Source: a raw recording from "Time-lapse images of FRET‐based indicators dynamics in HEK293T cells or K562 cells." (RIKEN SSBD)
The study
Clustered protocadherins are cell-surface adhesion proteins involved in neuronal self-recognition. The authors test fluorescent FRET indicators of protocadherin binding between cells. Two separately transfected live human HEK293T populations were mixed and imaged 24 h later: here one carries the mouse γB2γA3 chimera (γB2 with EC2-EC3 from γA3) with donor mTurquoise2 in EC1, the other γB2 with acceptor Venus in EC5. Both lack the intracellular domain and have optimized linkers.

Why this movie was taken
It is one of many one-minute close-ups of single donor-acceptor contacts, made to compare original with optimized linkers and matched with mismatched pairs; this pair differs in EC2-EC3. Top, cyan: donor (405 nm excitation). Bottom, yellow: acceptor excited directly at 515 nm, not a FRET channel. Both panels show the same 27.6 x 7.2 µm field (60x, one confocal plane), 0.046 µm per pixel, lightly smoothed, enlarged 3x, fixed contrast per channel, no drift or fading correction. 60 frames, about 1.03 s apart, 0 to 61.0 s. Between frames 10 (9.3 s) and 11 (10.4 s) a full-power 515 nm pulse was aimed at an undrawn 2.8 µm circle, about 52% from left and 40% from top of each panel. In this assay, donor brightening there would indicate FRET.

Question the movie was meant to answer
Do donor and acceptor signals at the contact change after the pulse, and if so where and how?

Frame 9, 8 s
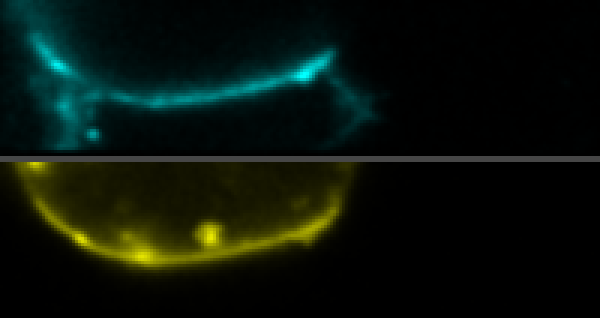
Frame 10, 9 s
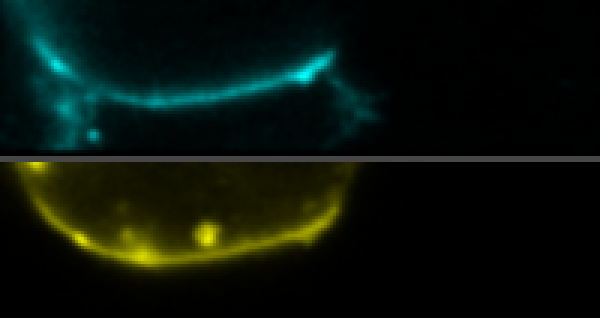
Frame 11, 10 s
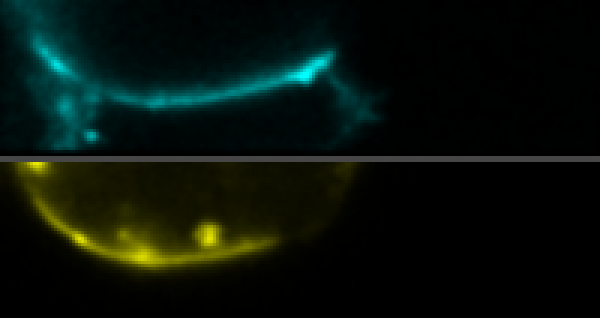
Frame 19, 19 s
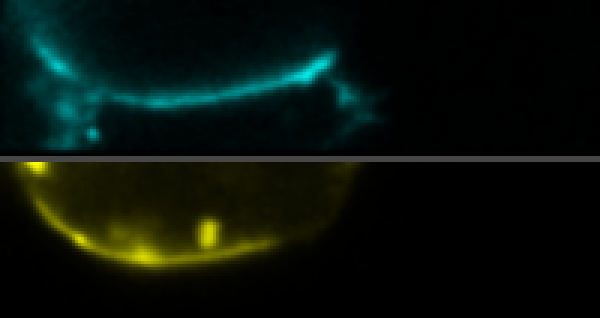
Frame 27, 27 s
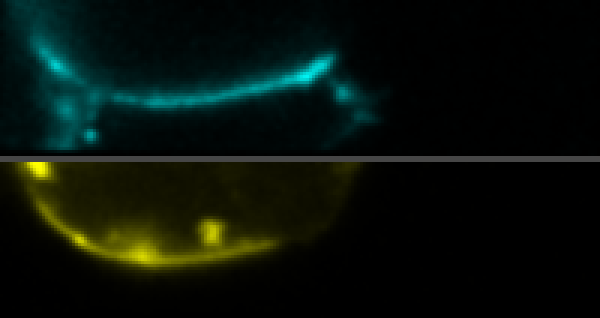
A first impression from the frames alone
Donor gain at the pulse decays while the acceptor stays destroyed. The notes record a local 7-8% donor step, about 5% until 17 s, 2-4% by 18-19 s and near baseline by 50 s, while Venus remains bleached. Static FRET with irreversible acceptor bleaching should give a lasting gain, so a transient response needs another process. Candidates are reversible photoactivation or dark-state recovery of mTurquoise2, settling of the corner membrane, exchange of dequenched donor with donor outside the zone, or a small real FRET part masked by imaging fade. The decay time could separate these and could set a detection floor for FRET in mismatched pairs.

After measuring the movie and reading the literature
Small donor step is real; its fading unproven
In one mismatched cell contact the donor brightens by about 4-6% right after the bleaching flash, but its later fading is no larger than changes seen elsewhere on unbleached membrane in the same movie, so it cannot be assigned to a special response of the fluorescent protein.

First, what could not be tested: no donor-only or acceptor-only contact and no lifetime data were available, so the cause of the step and of its fading stays open.

The movie asks whether donor on one cell brightens when acceptor on its neighbour is destroyed. The two proteins differ in the domains that set recognition, so little FRET is expected. The first reader saw a 7-8% donor gain at the bleached corner that faded while Venus stayed dark.

The step is real in this contact. A patch around the bleached membrane rises 6.0% at the pulse, against 0.8% scatter at unpulsed times, and the control does not rise. Tracking the membrane gives about 5%. The same measure finds a lasting 24% in the one matched contact. Steps beyond all nulls occur in 2 of 5 mismatched contacts. With the paper's own formula the five give 3.8, -0.6, 1.1, 1.8 and 0.0%, which fits its statement of no FRET for different pairs.

The fading is there in the numbers, but is not shown to be a response to the pulse. The pulsed circle loses 4.5% by frames 17-27 and 12.8% by the end; unbleached circles on donor membrane in the same movie span -5.1% to +2.0% and -20.1% to +11.1%. The early fall is near the edge of that range. Inside the bleached zone the kink and tip lose signal while the left shoulder keeps it, and images show the kink flattening as a blob forms in the neighbouring process.

Several results go the other way. The tracked ridge still decays. A box with corner and process keeps 5-6% to frame 30, but it was chosen after viewing, and symmetric enlargement still declines. A decaying step beats step plus fade at two of four mask sizes and ties at the other two. Correlation does not prove exchange between corner and process. Two controls give opposite answers.

Acceptor return is too small to matter. Photoactivation of cyan proteins by yellow-exciting light is published at 5-15% for CFP and Cerulean and remains possible for the step, but three mismatched contacts show only 1-2.7%.

Smoothing, enlargement and fixed contrast are the same in every frame, so they should not create a step at the pulse (inference). A fixed region on a single confocal plane can produce the decay by movement or focus. The lesson is technical: a mismatched contact can show a few percent, and its later course cannot be read without following the membrane and a donor-only control.

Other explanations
1. Reversible mTurquoise2 photophysics, about 12%. For: CFP and Cerulean gain 5-15% after YFP-wavelength light without YFP; decaying model preferred at 2 of 4 mask sizes; frame 11 exceeds frames 12-16 by 2.6%, 98th percentile of nulls. Against: three mismatched contacts with the same protocol step only 1.0-2.7%; frame-11 excess in the other five lies at the 25th-94th percentiles; mTurquoise response below 1% on beads in one study, although another reports reversible switching of it. No donor-only movie.
2. Small FRET or bystander FRET as source of the step, about 40%, compatible with the best explanation of the decay. For: localised to lost Venus. Against: mean apparent E over the five mismatched contacts is about 1.2% and the paper finds no FRET for this pair.
3. Coincident shape change as source of the step, about 25%. For: the corner was moving. Against: the step falls exactly at the pulse and exceeds every unpulsed time.
4. Exchange of dequenched donor with outside donor, about 7%. Not separable here; 1 of 1 matched contact does not decay.
5. Venus photoconverted to a cyan product, about 5%. Where Venus was lost without donor, donor changed 0.25 grey levels for 24 lost (34 px). Against this dismissal: such pixels gained 0.5 and 1.67 levels in two other movies, probably blur from the membrane (inference).
6. Re-quenching by returning Venus, under 3%. Venus at the corner goes only from 0.12 to 0.17.

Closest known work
Nearest: PMC3072413 (opened in part). CFP and Cerulean brighten 5-15% after YFP-wavelength light without YFP. Same size of step; differs in fluorophore and dose, and shows a plateau in fixed cells rather than a decay. What would be new is only a reversible form in mTurquoise2, and that is not shown here.
PMC8593154 (opened in part): same assay and pair, no FRET on average.
PMC2571114 (opened in part): shifts of a few pixels change efficiency (5.7% without registration, 14.6% with), plus fading and photoproduct errors.
PMC3487735 (opened in part): mTurquoise reversible response below 1%.
PMC3066204 (opened in part): reversible photoswitching of mTurquoise on beads and in cells.

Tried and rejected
- Dividing by one control region: two controls give opposite answers.
- Corner+process box as proof of conserved donor: chosen after viewing, and not reproduced by symmetric mask growth.
- Corner-process correlation: inconclusive.
- Pixel regression of gain on donor and acceptor loss: collinear (0.87), coefficients not interpretable.
- Control patch in other7 loses 36% through movement; ratio discarded.
- Clipping and repeated frames: negligible or absent.

